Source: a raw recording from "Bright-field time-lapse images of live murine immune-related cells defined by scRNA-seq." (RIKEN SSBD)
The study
Single live mouse cells were filmed without labels, then isolated by an automated cell picker and profiled by single-cell RNA sequencing, which gave each cell its type. One set covers three cell lines (T cell, leukemia, hematopoietic progenitor), apparently imaged as a mixture (inferred from the file name); another covers primary blood CD4+ T, CD8+ T and B cells.

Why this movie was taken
It is one recording of many in a collection pairing live-cell appearance with sequencing-defined type; it was not chosen for a particular event. This cell was typed as the leukemia line. Greyscale bright field, one focal plane, 20x objective; brightness is optical contrast and depends on focus, not a reporter. 30 frames, 1 min apart, 0 to 29 min. The field is 32 x 32 µm, enlarged 4x to 0.08 µm per pixel, with fixed contrast and no averaging. The crop appears re-centred on the cell in each frame (inferred), so travel cannot be measured and surrounding objects may seem to shift. No treatment or stimulus is recorded; medium, temperature and substrate are unknown. No structures are labelled.

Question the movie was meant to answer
What do the shape, outline and internal texture of a live cell of this type look like over about half an hour, and do they change?

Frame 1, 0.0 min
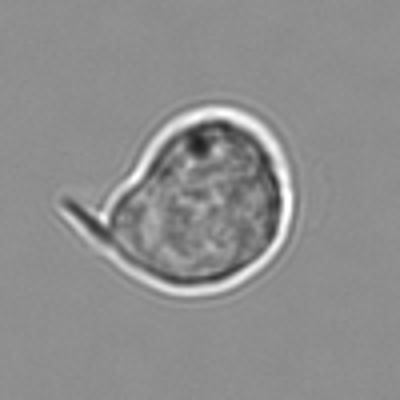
This is a single mouse leukemia-line cell, typed afterwards by its transcriptome, filmed unlabelled while it polarises its surface without any recorded stimulus. In blood-lineage cells generally, a thin actomyosin cortex under the plasma membrane pulls the cell toward a sphere, while local actin assembly or cortical weakening pushes out ruffles, blebs or spikes; a large nucleus fills much of the interior. The movie asks whether this balance, and the organelles inside, shift over half an hour.

Right now the cell is asymmetric and appears intact: its body, roughly 14 µm across, keeps a sharp, continuous refractile edge, tapers to one side and carries there a stiff-looking, straight projection about 5 µm long. That projection is probably an actin-supported protrusion, perhaps a thin lamella seen edge-on, or a trailing uropod-like tail or retraction fibre; one frame cannot say which end leads. The shallow concavity beside it suggests the cortex is not evenly tensed.

The cytoplasm and nucleus blend into one fine mottled texture, with no clear nuclear border or condensed chromosomes. A single dense granule about 1.5 µm wide sits near the cortex away from the projection, possibly a lipid droplet or lysosome, although its darkness depends on focus.

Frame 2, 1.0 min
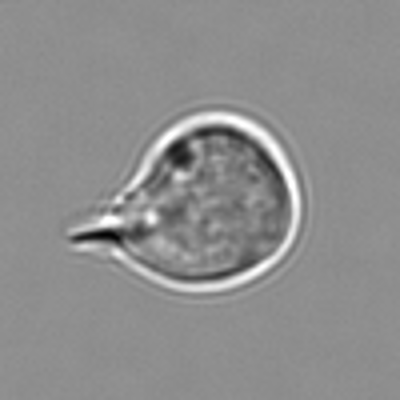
The cell is remodelling its polarised end within a minute, so the projection is a dynamic structure rather than the stiff, fixed spike I suggested. The projection has swung by roughly 45° while its base stays at about the same place on the body, and its root has thickened into a tapered neck with small irregular folds. The shallow concavity beside it has largely smoothed into the taper, making the cell teardrop-shaped. Probably actin is assembling and reorganising in a thin sheet or ruffle here, while cortical tension keeps the opposite side round; a flexible tail pivoting on an attachment is also possible.

The dense granule has shifted about 2 µm toward the projection, staying near the cortex. The nearly stationary base argues against simple rotation of the whole cell, so cytoplasmic flow or motor transport may contribute. The granule now looks two-lobed and a bright spot has appeared near the neck, but focus could explain both. The body's size is little changed, and its edge remains continuous.

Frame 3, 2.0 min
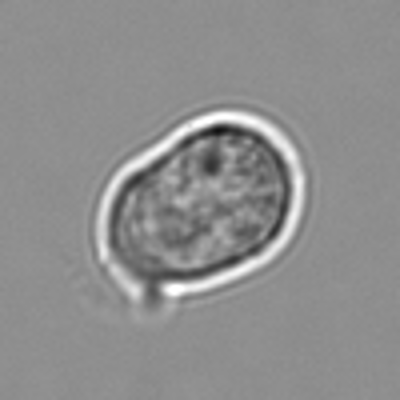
The cell has given up its narrow neck and redistributed its volume into a broader lobe, going from teardrop to a bean-like oval of roughly 16 by 11.5 µm within a minute. The tapered end is now wide and rounded, with a shallow waist on one flank, so cytoplasm has probably flowed into the former neck as cortical tension relaxed there, while the waist marks a flatter or more contracted stretch of cortex.

Only a small blurred nub, about 2 µm wide, remains visible at this end, interrupting the bright edge. The projection may have retracted to a stub, or it may now point out of the focal plane; the faint haze beside it favours some material still being there.

The dense granule is now blurred and lies farther inside, about 3 µm from its previous position, and looks like a single body again. It has swung roughly 40° around the cell away from the polarised end, while the nub has moved nearly 50° in the opposite sense, so turning in the image plane cannot explain the two together. Rolling out of the plane, which would also suit the granule's blur, or separate movement of the granule and the protrusion fits better. The coarser texture and heavier rim suggest a focus shift too.

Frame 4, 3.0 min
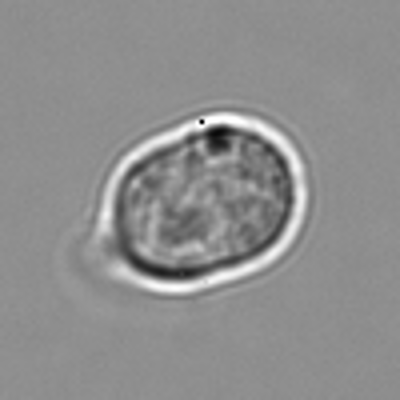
The cell is rounding up its body while keeping a protrusion at the polarised end, so the projection had not simply retracted to a stub, as I allowed at 2 min. The flank waist has become shallower and the body is now a more compact oval, roughly 15 by 12 µm, consistent with cortical tension evening out along that flank.

The weak spot in the bright edge has moved about 5 µm around the end, and a faint curved veil now spreads 3 to 4 µm beyond it. This is probably a thin, actin-rich sheet or ruffle sweeping sideways, largely out of focus; a bleb or a tail swinging out of plane would also fit.

The dense granule has moved nearly 2 µm outward and now abuts the cortex, with little change in angle around the cell. Since the protrusion shifted much more, in-plane rolling alone cannot explain both; local transport, cytoplasmic flow or tilting remain possible. The granule's deeper contrast may be focus.

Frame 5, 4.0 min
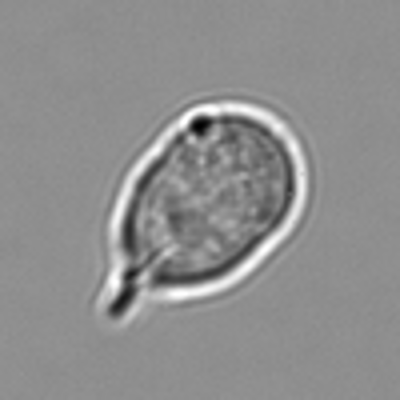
The cell appears to have turned as a unit, bringing its protrusion back into view. The granule, the protrusion's root and the body's long axis have all swung about 20° the same way around the cell centre. That agreement favours whole-cell rotation, unlike the previous interval, where the protrusion outpaced the granule.

The broad, faint veil is now a compact rod about 4 µm long and 1 µm wide, bent at its root. The same thin, probably actin-rich sheet may have tilted edge-on or returned to focus; folding or collapse into a tail is also possible. A streak continues from the root about 3–4 µm across the body, perhaps a membrane fold lying over or under it, or a cytoskeletal bundle.

The body tapers toward this root again, with flattened flanks, so the rounding at 3 min was temporary, although tilt may exaggerate the change. The granule stays at nearly the same depth under the surface and now presses into a small cortical bulge.

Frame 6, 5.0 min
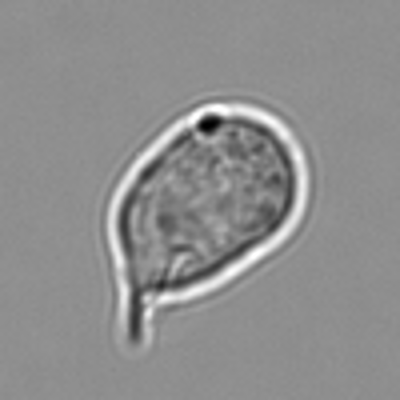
The cell is reshaping its polarised end locally rather than turning as a unit. The projection has swung about 25° and its root has slid roughly 1.5 µm around the cell, while the granule has shifted less than 1 µm along the cortex in the opposite sense, so in-plane rotation alone cannot explain this minute.

The projection is still about 4 µm long but now straighter, and one flank runs smoothly into it while the other meets it at a sharp corner. Cortical tension is probably drawing the body into this lopsided teardrop, perhaps with actin reorganising at the root; a tail pulled by an attachment would also fit.

The internal streak is now a hooked fold, its base nearly 2 µm from the projection's root. That weakens the idea of a straight cytoskeletal bundle running on from the projection and favours a membrane ruffle over or under the body, though tilt could change its outline. The granule stays pressed against the cortex, now slightly elongated along it.

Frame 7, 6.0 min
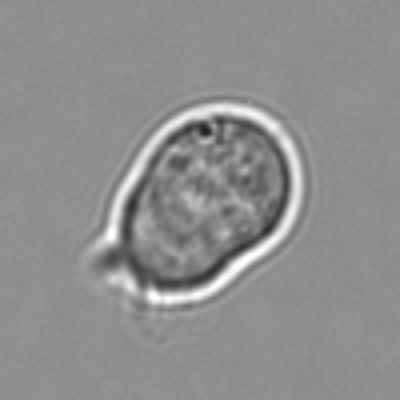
The cell is replacing its sharp, tapered end with a rounded lobe while the protrusion spreads along it. The former corner has filled out, and shallow waists now mark both flanks, deeper on the one facing away from the stub. Cytoplasm has probably flowed into this end as tension there eased, much as at 2 min.

The straight projection is now a short, blurred stub about 2.5 µm long. Its root lies roughly 3 µm back around the cell, toward the granule, reversing its movement of the previous two minutes. A faint veil spreads 3–4 µm beyond the lobe's tip, and the hooked fold over the body is gone. Stub, veil and fold may be parts of one thin, probably actin-rich sheet that shows as a rod when edge-on, so the reversal may only mean that a different edge of it is now visible. The veil's return supports this over a single attached tail, though a bleb or defocus remains possible.

The granule has moved only about 0.5 µm, so in-plane rotation cannot explain the protrusion's shift. It looks smaller and no longer bulges the cortex, perhaps through tilt or focus.

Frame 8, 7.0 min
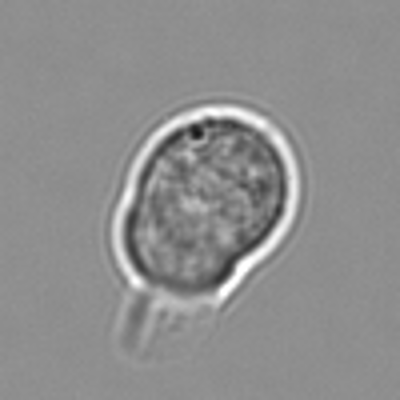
The cell now displays its protrusion as a broad, thin sheet. A pale lamella about 6–7 µm wide at its base extends roughly 5 µm from the lobe's tip, with the rod along one side. The body's bright rim is interrupted where the sheet joins, and the sheet is barely denser than the medium, so it probably excludes most organelles and is actin-rich. This strongly supports reading rod and veil as one sheet, the rod being a folded or edge-on margin. A bleb or single tail fits poorly. The sheet may have grown by actin assembly, or unfolded or tilted into view; travel cannot be measured, so I cannot say whether it leads.

The rod's root has moved about 3 µm around the end, roughly 20°, while the granule has moved only about 7° the same way, so rotation could explain only part of it. The flank waists have sharpened, perhaps through cortical contraction behind the lobe.

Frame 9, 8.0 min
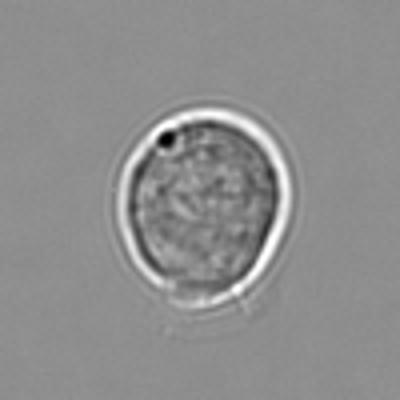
The cell is rounding up: both flank waists have smoothed away, leaving a compact oval of about 14.5 by 12 µm. Cortical tension has probably evened out, letting the lobe merge back into the body.

The sheet has become much less conspicuous but has not vanished. A faint arc persists about 2.5–3 µm beyond the body, compared with roughly 5 µm before. The rod is gone, leaving a gap in the bright rim near its expected root, while a spike about 1.5 µm long marks the sheet's other margin. The sheet may have partly retracted as actin disassembled, or its folded edge may have flattened or tilted out of focus; the bright rim returning across much of its base fits either.

The granule and the sheet's midpoint have both swung about 20° in the same sense around the cell, and the long axis has turned similarly. This suggests rotation as a unit, as at 4 min, overlaid on local reshaping. The granule again presses against the cortex; its larger, darker look may be focus.

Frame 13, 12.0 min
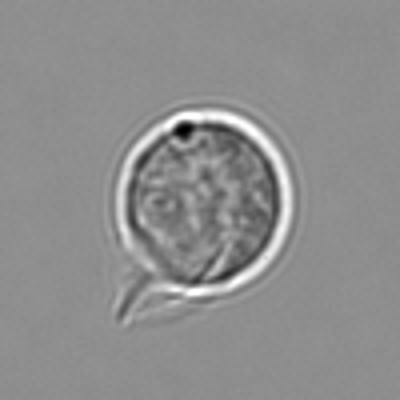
The cell keeps reworking one polarised end, and its thin sheet alternates between spread and folded rather than simply retracting. The veil was visible again at 9 min, with a short rod at one margin, and dim at 10. By 11 min it coexisted with two spikes, roughly 2–3 µm long and 5 µm apart, near its far margin, both gone a minute later. At 12 min a curved rod about 4.5 µm long meets a fainter second margin at a point, enclosing a pale triangle, strong support for one folded sheet. A fold about 4 µm long again crosses the body. Probably actin turnover reshapes the sheet, although tilt and focus contribute.

From 9 to 11 min a smooth, organelle-poor crescent lay just inside the flank near the sheet, then vanished. It may have been a shallow bleb-like lobe that cortical contraction reabsorbed, or overlapping sheet.

The body is now nearly round, about 13.5 by 12.5 µm. The granule has backed about 15° along the cortex, mostly after 10 min, undoing much of its swing at 8 min. The protrusion meanwhile reached far around the opposite flank and returned, so slow rotation cannot explain it all.

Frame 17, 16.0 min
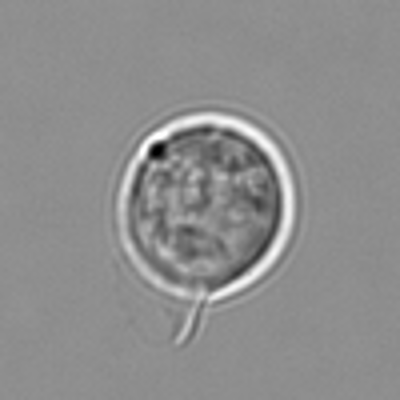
The cell stays almost round while its thin sheet keeps unfurling and folding, so most of the reshaping is now at the protrusion. The rod shortened to a spike about 2 µm long at 14 min. A minute later, a pale veil spread roughly 4 µm beyond the body along about 13 µm of its edge, nearly a third of the circumference, and the body's bright rim faded over part of that base. By 16 min the veil is largely lost from view, leaving a 4.5 µm rod, a faint arc beside it and a slight taper at its root.

The spike and the new rod both lie within the span the veil covered, about 65° apart and on either side of its middle. They are therefore probably different folds or margins of one broad, actin-rich sheet, so earlier "swings" of the rod may partly be changes in which edge was visible. Tilt and focus could contribute.

The granule has crept about 25° along the cortex, mainly in the first and last minutes. Between 13 and 14 min the visible root shifted about 40° the opposite way, so rigid in-plane rotation alone cannot explain both; cortical flow or tilting may contribute.

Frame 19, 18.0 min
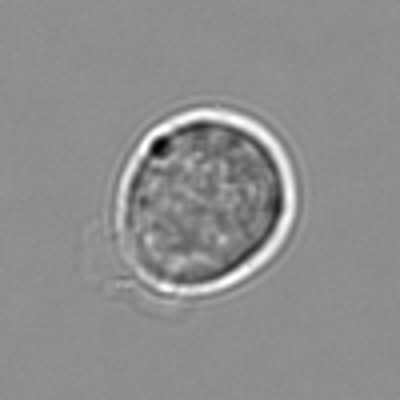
The cell has reopened its folded protrusion into a broad sheet while the body stays put. The 4.5 µm rod is gone by 17 min, replaced by a low, crumpled frill hugging the body with two bright knots in it. By 18 min a faint veil spans roughly 11 µm of this end, reaching about 3 µm out. A short streak divides it into two lobes, probably a crease, and the body's bright rim fades over part of the base. The sheet has probably collapsed, or tilted toward the viewing axis, and then spread again through actin assembly; unfolding alone could do the same.

The visible fold now meets the body about 40° farther around, yet the granule has moved only a few degrees, so rotation in the image plane cannot explain the shift. The granule is therefore probably held at a cortical site outside the active region.

The flank beside the sheet has flattened, making the body slightly oval, perhaps from uneven cortical tension. The finer interior texture may be focus.

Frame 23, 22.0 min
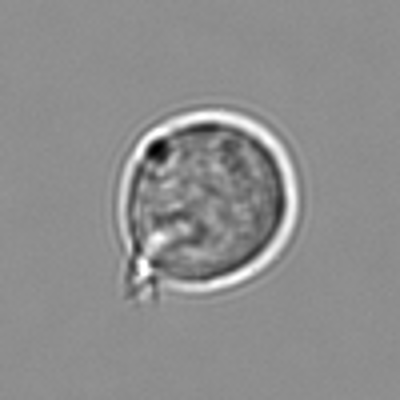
The cell is folding its open sheet into a narrow ruffle while tension keeps the body round. At 19 min the sheet stood fully spread, about 4 µm long and bounded by two margins roughly 7–8 µm apart, the clearest evidence yet that separate "spikes" are edges of one lamella. Within a minute it crumpled into a bent rod. By 21 min a rod about 4.5 µm long ran without a break into a curved fold some 8 µm across the body, and by 22 min this had shortened to a forked stub, a bright knot and a 4 µm fold.

That continuity suggests the sheet's base extends over or under the body, so some of its earlier disappearances may have been sweeps along that surface. Actin turnover and contraction probably drive this, although an internal bundle or tilt remains possible.

The flattened flank has rounded out. The granule has barely moved along the cortex, consistent with it being held outside the ruffling region; its brief inward shift at 20 min may be focus or tilt.

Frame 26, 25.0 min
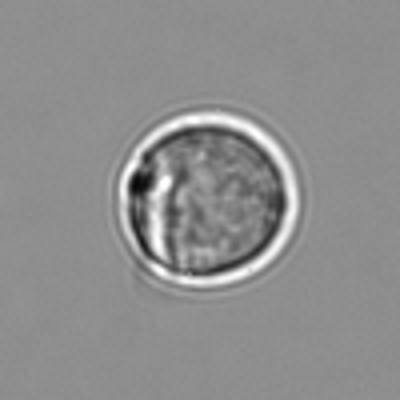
The cell has brought its thin sheet over or under its own body, so the outer edge now looks almost unpolarised. At 23 min a rod about 4.5 µm long met a fold of similar length across the body at a bright root. By 24 min both were gone and only a faint arc lay outside the closed bright rim. At 25 min a fold about 7.5 µm long crosses the body roughly 2 µm inside the flank, one end near the former root. This strengthens the idea of a single ruffle sweeping along the surface, probably through actin turnover and contraction, though the whole cell could have tilted.

The granule held still until 23 min, then moved about 3 µm along the cortex toward the ruffling side, mostly within one minute. It now sits beside the fold's other end, so my picture of it as held outside the active region no longer holds. Because the former root and the fold's nearer end almost coincide, in-plane rotation fits poorly; cortical flow or tilt could carry the granule.

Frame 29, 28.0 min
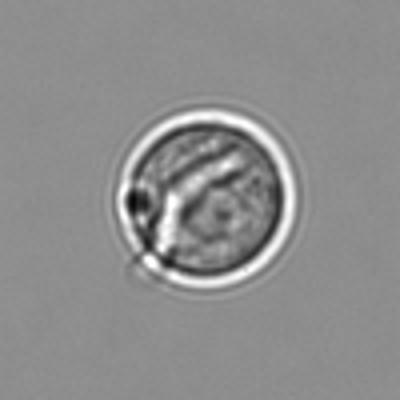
The cell is sweeping its ruffle farther over or under its body while the body itself stays round, about 12.5 µm across. The fold beside the flank faded at 26 min. It reappeared at 27 as two pieces, one near the flank and a wavy one running inward from beside the granule, and by 28 it forms one sharply bent band about 10 µm long, roughly 4 µm inside the flank at its bend. A band that breaks and rejoins within a minute fits actin turnover in a flexible sheet better than a stable internal bundle, though focus could hide segments.

The band meets a bright knot in the rim with faint haze outside, probably the sheet's root. A small notch marked nearly the same place at 27 min, and haze lay there at 25, so the root has probably stayed put. A fleck on the rim at 26 min, about 40° farther from the granule, was then more likely another margin of the sheet. The granule crept about 1.5 µm toward this steady root, so local transport or cortical flow fits better than the whole cell turning in the image plane; tilt remains possible.

A rounded zone about 4 µm wide, now with a dark centre, is visible throughout these minutes and was faintly there at 24 min, before the fold appeared beside it. That favours nuclear structure, although another surface fold is possible.

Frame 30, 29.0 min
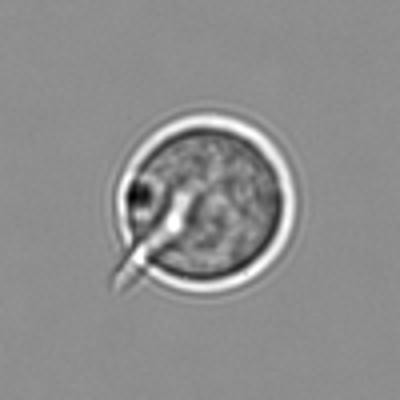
The cell has swung part of its ruffle back outside the body, so the polarised end persists even when the outline looks nearly round. A rod about 3 µm long now projects from the bright root, where only haze showed a minute ago, and it continues inward without a break as a bent band roughly 6 µm long. The band's far arm has largely faded, and its bend has moved toward the root. One thin sheet folded edge-on, partly outside and partly over or under the body, would explain this, with actin turnover and contraction probably reshaping it; tilt or focus could hide the lost arm.

The granule and the root have both shifted about 10° the same way around the cell, so slight whole-cell rotation is plausible, but the bend's opposite shift needs local reshaping or tilt. The rounded zone remains faintly visible although the fold beside it changed, modestly favouring nuclear structure over another fold.

Over the half hour, the cell lost its teardrop and bean shapes and became rounder, while its ruffle stayed active.

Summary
This leukemia cell balances two surface systems: a contractile cortex that probably rounds the body, and a thin, probably actin-rich sheet at one end that keeps changing form. In the first 7 min both were active. The body passed from asymmetric to teardrop (1 min), bean (2 min), a tapered form (4–5 min, about 17 by 11 µm at its longest) and a waisted shape with a rounded lobe (6–7 min), as cytoplasm probably flowed into the polarised end whenever tension eased there. The waists smoothed away at 8 min, and the body was nearly round by 12 min, flattening briefly around 18 min and ending about 12.5 µm across.

The sheet did not quieten. It appeared as a rod, veil or forked margins (7, 15, 18 and 19 min), often switching within a minute. Its folds crossed the body at 4–5 and 12 min and in most frames from 21 min, and at 29 min it lay partly outside and partly over or under the cell. Meanwhile the dense cortical granule went back and forth, retreating at 2 min and from 10 to 12 min, and came close to the sheet's root only after 23 min. Whole-cell turning probably contributed at times (4 and 8 min), but rotation in the image plane could not explain every change.

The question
The movie answers the question partly. This live cell has an intact outline, 11–17 µm across while changing shape and 12–13 µm once round, a finely mottled interior without a clear nuclear border, one dense cortical granule and a mobile thin protrusion. Shape clearly changes: compare the asymmetric body at 0 min and the tapered oval at 4 min with the compact oval at 8 min and the near-circle at 29 min. The outline alternates between bearing a rod (0, 4, 29 min) and a faint veil (8, 18 min).

Texture is less certain, because focus and tilt alter its grain. The granule's position and the late surface fold are the most trustworthy internal changes; a rounded zone seen at 24 and 26–29 min may be nuclear structure. One cell cannot show what is typical of the line: two other recordings typed as the same line show a long cell with large ruffles and tails, and a smaller compact cell with brief protrusions. Travel is unmeasurable.

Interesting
1. Rod, veil and cross-body fold may be one sheet seen at different angles. In migrating neutrophil-like HL-60 cells, 3D imaging showed that pseudopods are free-standing sheets under 0.75 µm thick, built by Arp2/3-dependent actin assembly [PMC5614560], so a sheet of this kind is plausible here. Confidence is fairly high that the forms are linked (7, 12, 19, 21, 29 min), but lower that actin turnover drives them. Fast 3D imaging with an F-actin marker, with and without Arp2/3 inhibition, would test this.

2. Rounding and ruffling appear separable: the body rounded while the sheet stayed active. Its long axis shortened from about 17 to 13 µm while its short axis widened from about 11 to 12.5 µm, which suggests a real change of shape, since simply tipping up an elongated cell with a circular cross-section would leave the short axis unchanged. Cortical tension and protrusion may be independently controlled, or the body may have detached. Confidence is moderate. Myosin inhibition, cortical-tension measurement and adhesion imaging could distinguish these; a DNA dye would check for early mitotic rounding, though no condensed chromosomes were evident.

3. The granule ended roughly 80° around the cell from where it began. Its angular gap to the visible root was not steadily closing: it varied between about 75° and 165° for most of the movie and fell to about 50° only after 23 min. This could reflect transport, cortical flow or out-of-plane rolling. Confidence is high for the late approach and low for its cause. Lysosome and lipid-droplet dyes, microtubule depolymerisation and 3D surface landmarks would help.

